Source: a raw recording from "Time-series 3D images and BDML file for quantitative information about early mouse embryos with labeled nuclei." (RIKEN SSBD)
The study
Fifteen living ICR mouse embryos with fluorescent histone H2B were imaged in 3D every 10 min for about 3.5 days from the pronuclear stage, to develop a method for segmenting nuclei. Eleven carry H2B-mRFP1; four, imaged under different conditions, carry H2B-mCherry.

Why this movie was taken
It is one recording of that collection, not chosen for what it shows, and may be uneventful. It films one preimplantation embryo (Jcl:MCH(ICR)) in culture, by confocal fluorescence with a 20x oil lens; no treatment is recorded. Grey is H2B-mRFP1, marking chromatin (nuclei, mitotic chromosomes, polar-body chromatin); cell outlines are not labelled. Single panel, field 106 x 100 µm, 0.2 µm per pixel after 4x enlargement. Only every 50th time point is kept: 11 frames, 8 h 20 min apart, 0 h to 83 h 20 min after imaging began (inferred from file numbers; time since fertilisation unknown). Whole divisions can fall between frames, and single nuclei cannot be reliably followed. Each frame is a maximum projection of 51 planes 1.75 µm apart, so nuclei can overlap. Light smoothing; one fixed contrast (gamma 0.55, brightest spots clipped); no bleaching or drift correction.

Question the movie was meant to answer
How do the number, size, shape, brightness and arrangement of the labelled chromatin bodies compare from frame to frame in this embryo?

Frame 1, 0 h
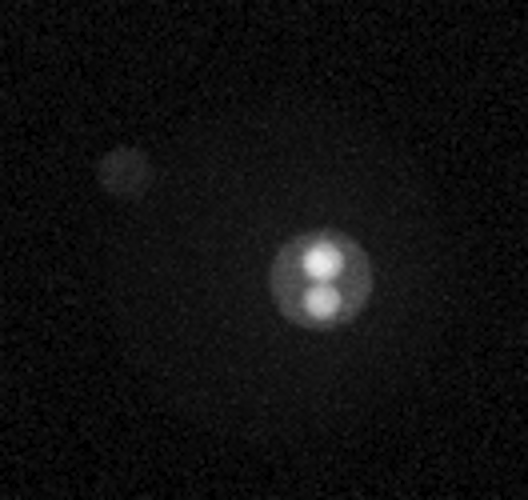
The system is a one-cell mouse embryo beginning preimplantation development. Fertilisation leaves maternal and paternal genomes in separate pronuclei, with polar bodies outside the zygote. The pronuclei replicate their DNA, approach each other and enter the first mitosis. Cleavage then partitions the egg's cytoplasm among smaller blastomeres, and after compaction the embryo normally forms a blastocyst with trophectoderm and inner cell mass. H2B-mRFP1 incorporates into nucleosomes, so its number, size and compaction report nuclear division and state; excess unincorporated protein can also sit free in nuclei. Nothing is being perturbed; the recording asks how far and how regularly this embryo divides.

The embryo now appears to be in interphase before first cleavage. H2B-mRFP1 fills a smooth, round compartment about 20 µm across, the size of a large pronucleus, with no condensed chromosomes. Two intense spheres, 5 to 7 µm wide and about eight times brighter than the surrounding nucleoplasm, lie within its outline. They are probably nucleolar precursor bodies that have taken up excess H2B-mRFP1, because they are large and rounded for chromatin, although compact chromatin remains possible. Three sibling embryos show two separate pronuclei at this time, with much weaker central bodies. Mouse pronuclei usually fuse their precursor bodies into one (PMC6101414), so two spheres would fit two superimposed pronuclei; a single abnormal pronucleus cannot be excluded. A faint body of about 10 µm, some 45 µm away at the zygote's edge, is probably a polar body nucleus.

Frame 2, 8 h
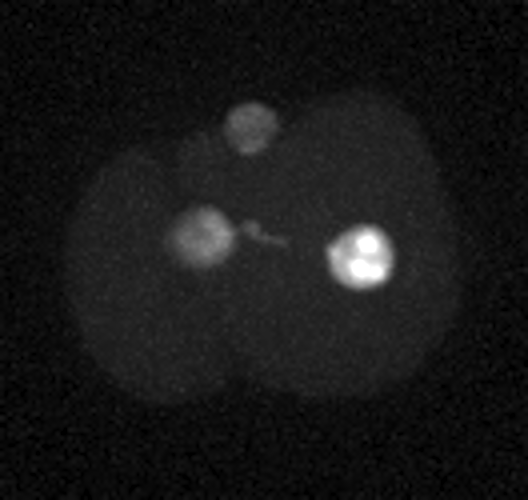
The zygote has completed its first cleavage: H2B-mRFP1 marks one nucleus in each of two large lobes, the blastomeres, which are outlined by a faint haze that is probably unincorporated H2B-mRFP1, released when the nuclear envelope broke down. At 12 to 14 µm, the daughter nuclei are much smaller than the earlier pronucleus, so they may have re-formed recently. A sibling embryo with similarly small nuclei at this time has a fainter haze, while two with larger nuclei have lost it, which fits.

Segregation was probably imperfect. A thin strand with a small bead trails about 10 µm from near the dimmer nucleus toward its sister, whose near edge is drawn to a point. This fits a broken chromatin bridge or lagging chromosome, with the bead as a possible micronucleus, though anaphase itself was not captured. The three siblings show no such strand.

One nucleus is far brighter and holds intense foci, perhaps nucleolar precursor bodies again loaded with H2B-mRFP1, as in the siblings' two-cell nuclei. The other looks blurred and may lie deeper, so unequal brightness does not establish unequal DNA content. The probable polar body nucleus now sits near the cleft and has brightened about sixfold, far beyond the siblings' polar bodies, so it probably keeps accumulating reporter in an unusually productive polar body.

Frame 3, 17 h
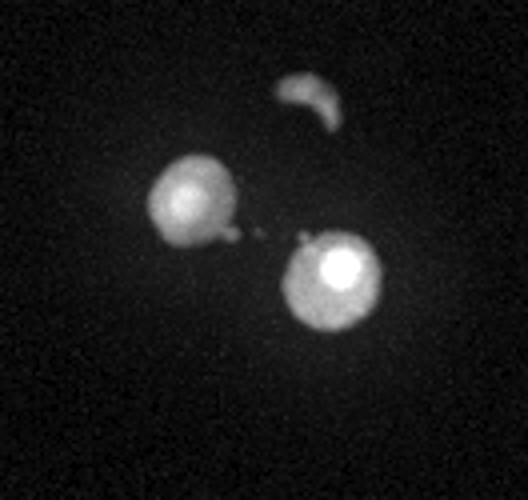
Both blastomeres remain in two-cell interphase, and their nuclei have grown from 12–14 µm to about 17–19 µm across. That is roughly a two- to threefold volume increase, supporting the idea that they had recently re-formed at 8 h. Import of nuclear proteins and chromatin decondensation probably drive it; DNA replication may be complete, but the label cannot show that. The cytoplasmic haze has nearly gone, consistent with free H2B-mRFP1 entering nuclei or being degraded.

The brighter nucleus now holds one intense sphere about 8 µm wide instead of several foci. Nucleolar precursor bodies, which are liquid-like and can fuse (PMC6101414), may have merged and taken up more reporter; this fits less well with compact chromosomes. Its sister has a similar but dimmer, blurred body. Three sibling embryos imaged the same way had intense foci at 8 h but show only finely mottled nuclei by now, so this embryo retains its spheres unusually long.

The trailing strand is now a small body at each nucleus's facing edge plus a faint speck between them. This strengthens the broken-bridge reading, with the bodies being nuclear buds or micronuclei. The probable polar body nucleus is now a crescent, perhaps squeezed between the blastomeres and zona, or degenerating.

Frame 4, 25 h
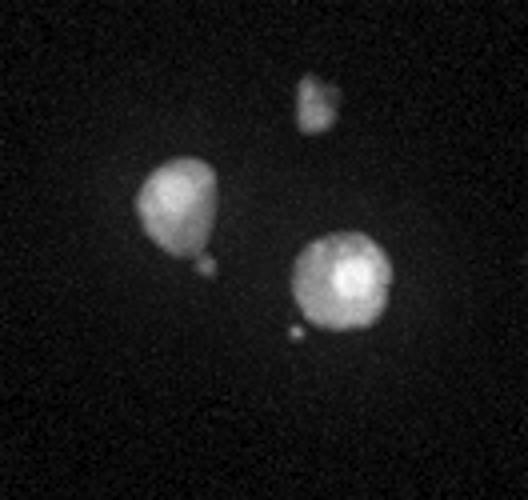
Both blastomeres are still in two-cell interphase, with no condensed chromosomes. The rounder nucleus has stopped growing at about 19 µm, which suits a late, probably G2, phase. Since first cleavage fell between 0 and 8 h, this stage has lasted 17–25 h. Mouse two-cell cycles commonly last about 20 h, and three sibling embryos also still have two nuclei, so the embryo need not be delayed yet.

The sister nucleus is now D-shaped, flattened on one side and about 15 by 19 µm. Cytoskeletal or neighbouring pressure may deform it, though tilt could contribute. The siblings' two-cell nuclei are flattened or indented too, so this is not by itself a defect.

The small body beside the rounder nucleus now lies clear of its outline and has shifted to another side. That favours a free micronucleus over a bud; the other body remains close to its nucleus, and the speck between them is gone.

The intense sphere is still present at about 8 µm, and it and the nucleoplasm are both somewhat dimmer, so reporter leaving a maturing nucleolar body cannot be told from general loss or a change of depth. The probable polar body nucleus is now compact and irregular, from reorientation or degeneration.

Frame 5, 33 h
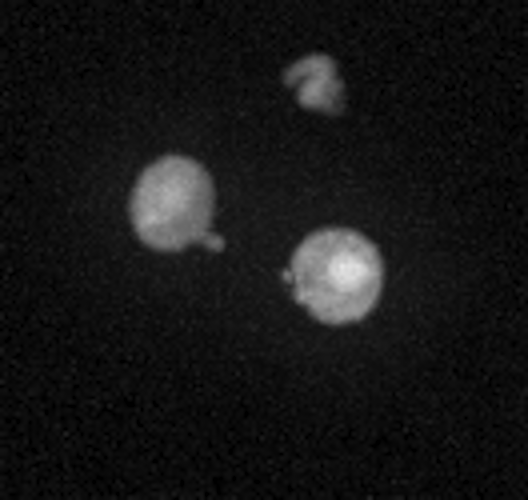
The embryo now looks overdue for second cleavage: both blastomeres remain in interphase, with smooth H2B-mRFP1 nuclei and no condensed chromosomes, at least 25 h after first cleavage. Three sibling embryos, also two-cell at 8 and 25 h, each show four nuclei by now, so this one has fallen behind. With no further nuclear growth (the rounder nucleus is 18–19 µm), a G2 hold is plausible. Light, medium and strain are probably shared with the siblings, so a general culture-dependent two-cell block is a poor sole explanation. A cause particular to this embryo fits better, such as a DNA-damage checkpoint, incomplete genome activation or unusual sensitivity to stress; the label cannot separate them.

The sister nucleus has relaxed from its D-shape to an oval of about 17 by 19 µm, so its flattening was reversible or due to tilt. Its small body now joins it by a short neck, favouring a nuclear bud, although overlap could mimic one. The other micronucleus has moved back toward the rounder nucleus's edge.

Both nuclei and the intense sphere have dimmed, so reporter loss or bleaching probably outpaces synthesis. The probable polar body nucleus is now hooked and lobed, consistent with degeneration or reorientation.

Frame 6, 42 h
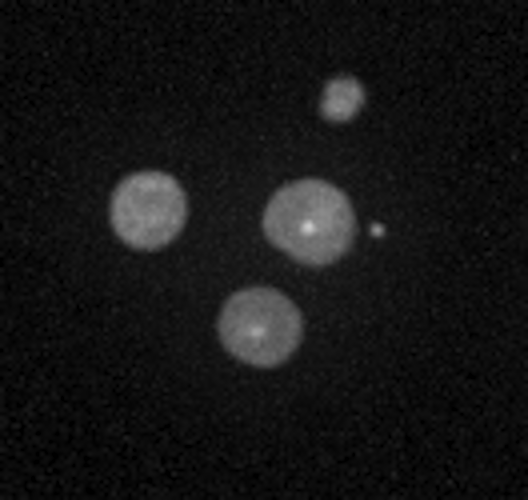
At least one blastomere has escaped the suspected hold and divided: three large, smooth interphase H2B-mRFP1 nuclei replace two. The two-cell stage was therefore prolonged, but permanent arrest of both blastomeres is ruled out. The embryo is either at an asynchronous three-cell stage or has four nuclei, two of them superimposed; the slightly indented outline of the largest nucleus allows the latter. Failed cytokinesis remains possible because cell borders are unlabelled.

The nuclei measure about 15.5, 17 and 18 µm, so none looks freshly re-formed like the 12–13 µm nuclei at 8 h. Two share a small, intense focus and may be sisters, leaving the finely textured third as a possible undivided blastomere, although its smaller size argues against that. The large intense sphere is gone, as expected if mitosis dismantled its nucleolar body.

The bud and its neck are gone; one compact 3 µm body beside the largest nucleus is probably an inherited or new micronucleus. The probable polar body nucleus has rounded to about 9 µm, too small to count confidently as a fourth blastomere nucleus.

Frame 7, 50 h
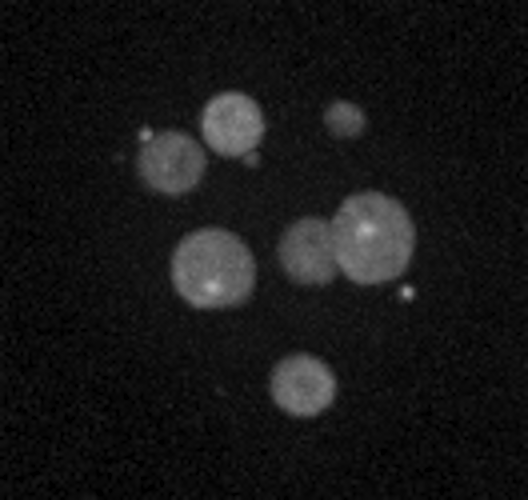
The embryo has resumed cleavage asynchronously and now has six interphase nuclei. Two, still about 17 and 18 µm and each holding an intense focus, look like the focus-bearing pair from 42 h, so they have probably not divided. The other four are only 12.5–13.5 µm and lack an intense focus, as expected for products of a recent division. One nucleus would need two rounds within 8 h to yield four, so this favours four nuclei at 42 h, one of them hidden. The third nucleus then was therefore probably not an undivided blastomere.

The simplest lineage is that both two-cell blastomeres divided and one daughter pair has divided again, ahead of the other. Six cells remain unproven without borders.

Segregation errors probably continue: small bodies now lie beside two small nuclei, possibly new or inherited micronuclei, while the largest nucleus retains its compact one. The probable polar body nucleus is smaller and dimmer, consistent with degeneration or greater depth.

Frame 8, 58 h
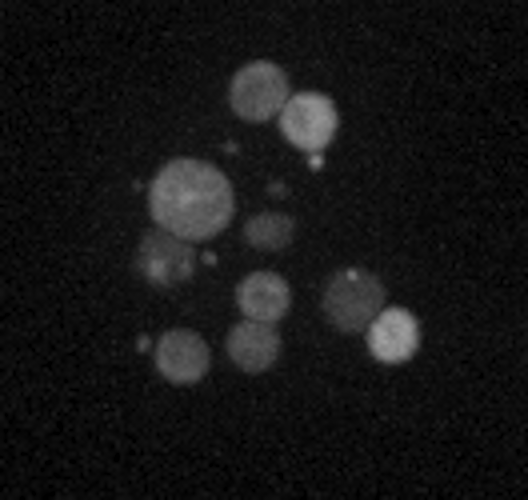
The embryo keeps cleaving, still out of step: about nine nucleus-sized H2B-mRFP1 bodies replace six. Eight are smooth and round, hence in interphase. Seven measure only 10.5–12.5 µm, whereas one remains about 17 µm with a diffuse focus and is probably an undivided survivor of the large pair. Its counterpart has probably divided, but that alone would give seven nuclei, so one or two of the smaller nuclei have probably divided too. Alternatively, some were hidden at 50 h; the nuclei have rearranged too much to trace lineages. Smaller blastomeres commonly have smaller nuclei, so the large one suggests a lagging cell or extra DNA from a failed division.

The ninth body, beside the large nucleus, is dim and patchy, perhaps a deep or degenerating nucleus. A dim oval of about 7.5 by 10 µm is probably the polar body nucleus, though a small blastomere nucleus is possible.

Small bodies have increased to about six, several beside nuclei, consistent with further missegregation or fragmentation. Borders are unlabelled, so neither cell number nor compaction is established.

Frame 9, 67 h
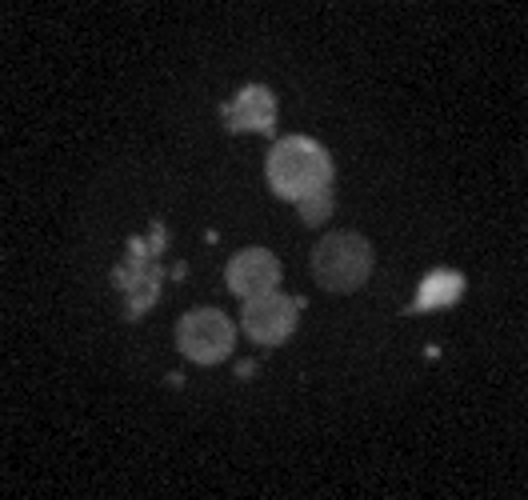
The embryo has stopped gaining nuclei and now shows signs of abnormal mitosis, nuclear degeneration, or both. Five smooth interphase nuclei of about 11–13 µm remain, alongside three irregular H2B-mRFP1 masses. That is eight large bodies against about nine at 58 h.

The 17 µm nucleus is gone. Near its former site lies a knobbly cluster of about 10 by 20 µm, which could be scattered chromosomes in a prolonged mitosis or a nucleus breaking into lobes. It may also include the patchy body seen there before. A second, jagged mass fits condensing chromosomes or early fragmentation. The third is compact, intense and drawn to a point, suggesting pyknosis or a daughter trailing a chromatin bridge, though no matching sister is visible. Cleavage mitoses are brief, so three normal ones caught together would be unlikely unless synchronised.

About six small bodies persist, so chromatin loss or fragmentation is not resolved. The dim bulge against the largest nucleus is probably the polar body nucleus, a bud or an overlapping nucleus.

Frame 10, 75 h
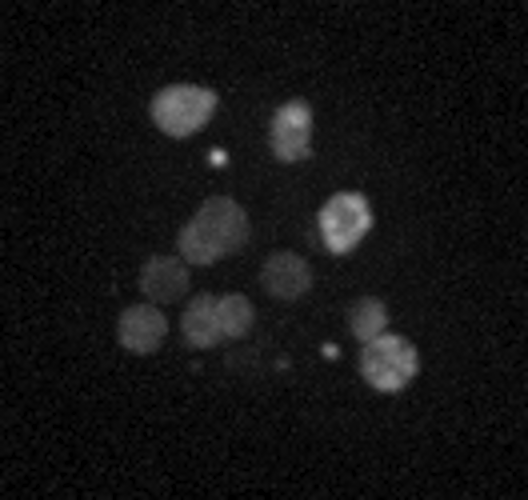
The embryo has resumed gaining nuclei: about eleven nucleus-sized H2B-mRFP1 bodies, plus a dim 7.5 µm oval that is probably the polar body nucleus, replace eight. The knobbly cluster and the tailed mass are gone. With the count rising, at least some of the irregular masses at 67 h were probably mitoses that finished, but the nuclei cannot be traced and others may have broken down, so degeneration remains a live reading.

The nuclei now fall into two groups. Seven are dim, smooth and 8–10 µm across, as expected for smaller cells after further cleavage; two pairs of them overlap. Four along one side are brighter, 8–13 µm, and mostly oval or angular. One carries its chromatin as a clumped rim around a darker centre and another is coarsely mottled, which could be early prophase or chromatin margination in a dying cell; one frame cannot decide. Greater brightness may reflect more DNA, compaction or shallower depth.

Four or five small bodies remain, so missegregated or fragmented chromatin persists. Around eleven nuclei after 75 h is well behind three sibling embryos, which show about twenty or more, one of them already ringing a dark, cavity-like space.

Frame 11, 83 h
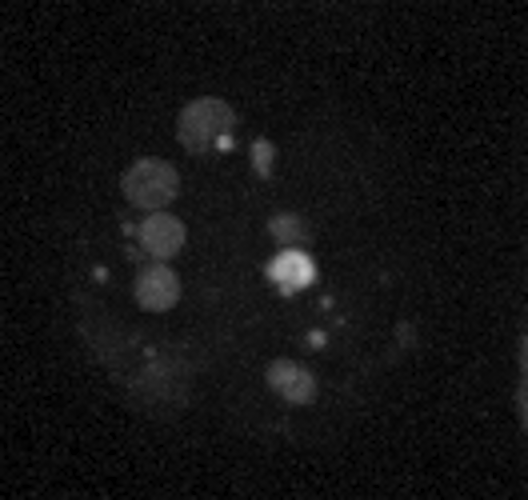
The embryo is now losing intact nuclei and appears to be degenerating in part: about eight nucleus-sized H2B-mRFP1 bodies replace eleven. Four remain smooth, round and 9–11.5 µm across, so some cells still look like healthy interphase. Overlap or rearrangement could hide others.

One intense, 9 µm body has clumped chromatin and a protruding bleb, which suggests pyknosis, although abnormal mitosis is possible. A dim body of 7 to 8 µm lies partly behind it and could be a small nucleus or the polar body nucleus. A two-lobed body could be a fragmenting nucleus or an overlapping pair, and a smaller, tapered one is probably a fragment. Small bodies have increased from four or five to about eight, consistent with nuclear breakdown added to earlier missegregation. A faint haze opposite may be released reporter, autofluorescence or deep signal.

The space between the nuclei might be a cavity, but a blastocyst is unlikely. The nuclei span only about 50 by 60 µm, no wider than at 50 h, whereas three sibling embryos now have some thirty or more visible nuclei spread over 80–100 µm, many of them elongated around the rim as in an expanded blastocyst.

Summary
A mouse embryo cleaves by partitioning egg cytoplasm among smaller blastomeres, each cycle replicating and segregating chromatin, which H2B-mRFP1 reports. This embryo began with one visible pronuclear outline at 0 h and completed first cleavage by 8 h, leaving a chromatin strand that fits a broken bridge. Its two nuclei grew from 12–14 to 17–19 µm by 17–25 h, then waited: both were still in interphase at 33 h, when three sibling embryos had four nuclei, so the two-cell stage was delayed. Cleavage then resumed out of step, with three visible nuclei at 42 h (a fourth probably hidden), six at 50 h and about nine at 58 h. At 67 h three of eight large bodies were irregular, from mitosis, degeneration or both. About eleven nuclei at 75 h suggest that some divisions finished, but only about eight bodies remained at 83 h, one probably pyknotic. The embryo was slow and probably partly degenerating, and it did not expand, whereas the siblings looked like blastocysts.

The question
The movie answers this partly. Visible nuclear bodies numbered 1 (0 h), 2 (8–33 h), 3 (42 h), 6 (50 h), about 9 (58 h), 8 (67 h), 11 (75 h) and 8 (83 h). Diameters were about 20 µm at 0 h, 12–14 µm just after cleavage (8 h), 17–19 µm at 17–33 h, 15–18 µm at 42 h, then mostly 8–13 µm. Nuclei were mainly round and smooth until 58 h; irregular masses appeared at 67 h and a clumped, blebbed one at 83 h. Smooth nuclei dimmed overall from 17 h, while some compact bodies stayed bright. Nuclei went from two separated ones to a group that stayed roughly 50–70 µm across. Overlap, depth and 8 h gaps limit late counts, brightness and lineage.

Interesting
1. Small chromatin bodies follow the strand of 8 h, and several are present from 50 h onward. Early missegregation may have produced micronuclei and aneuploid cells. In other mouse embryos, micronuclei from the first mitosis went with aneuploidy at the two-cell stage, and micronucleus-forming errors lowered blastocyst formation (PMC6972754). I am fairly confident that the first segregation was faulty, less so that later bodies descend from it. The full 10-min 3D series, centromere and lamin labels, and single-cell sequencing would test this.

2. The two-cell stage was long but reversible. Three siblings recorded the same way passed it by 33 h, so shared light or culture stress is a poor sole cause. DNA damage, late genome activation or an embryo-specific sensitivity could hold the cells in G2. The delay is well supported; its cause is unknown. γH2AX and nascent-RNA staining, and checkpoint-inhibited controls, could separate these.

3. Intense H2B-mRFP1 spheres occupy the pronucleus and persist in the two-cell nuclei to 33 h, with only small foci at 42 h; the siblings lost theirs by 17 h. Nucleolar precursor bodies may store excess histone and release it as they mature, so slow release could mark a slow nuclear programme. This is moderately likely, because identity is inferred from shape. Co-labelling NPM2, a component of these bodies (PMC6101414), with a DNA dye and FRAP, at several reporter doses, would test it.

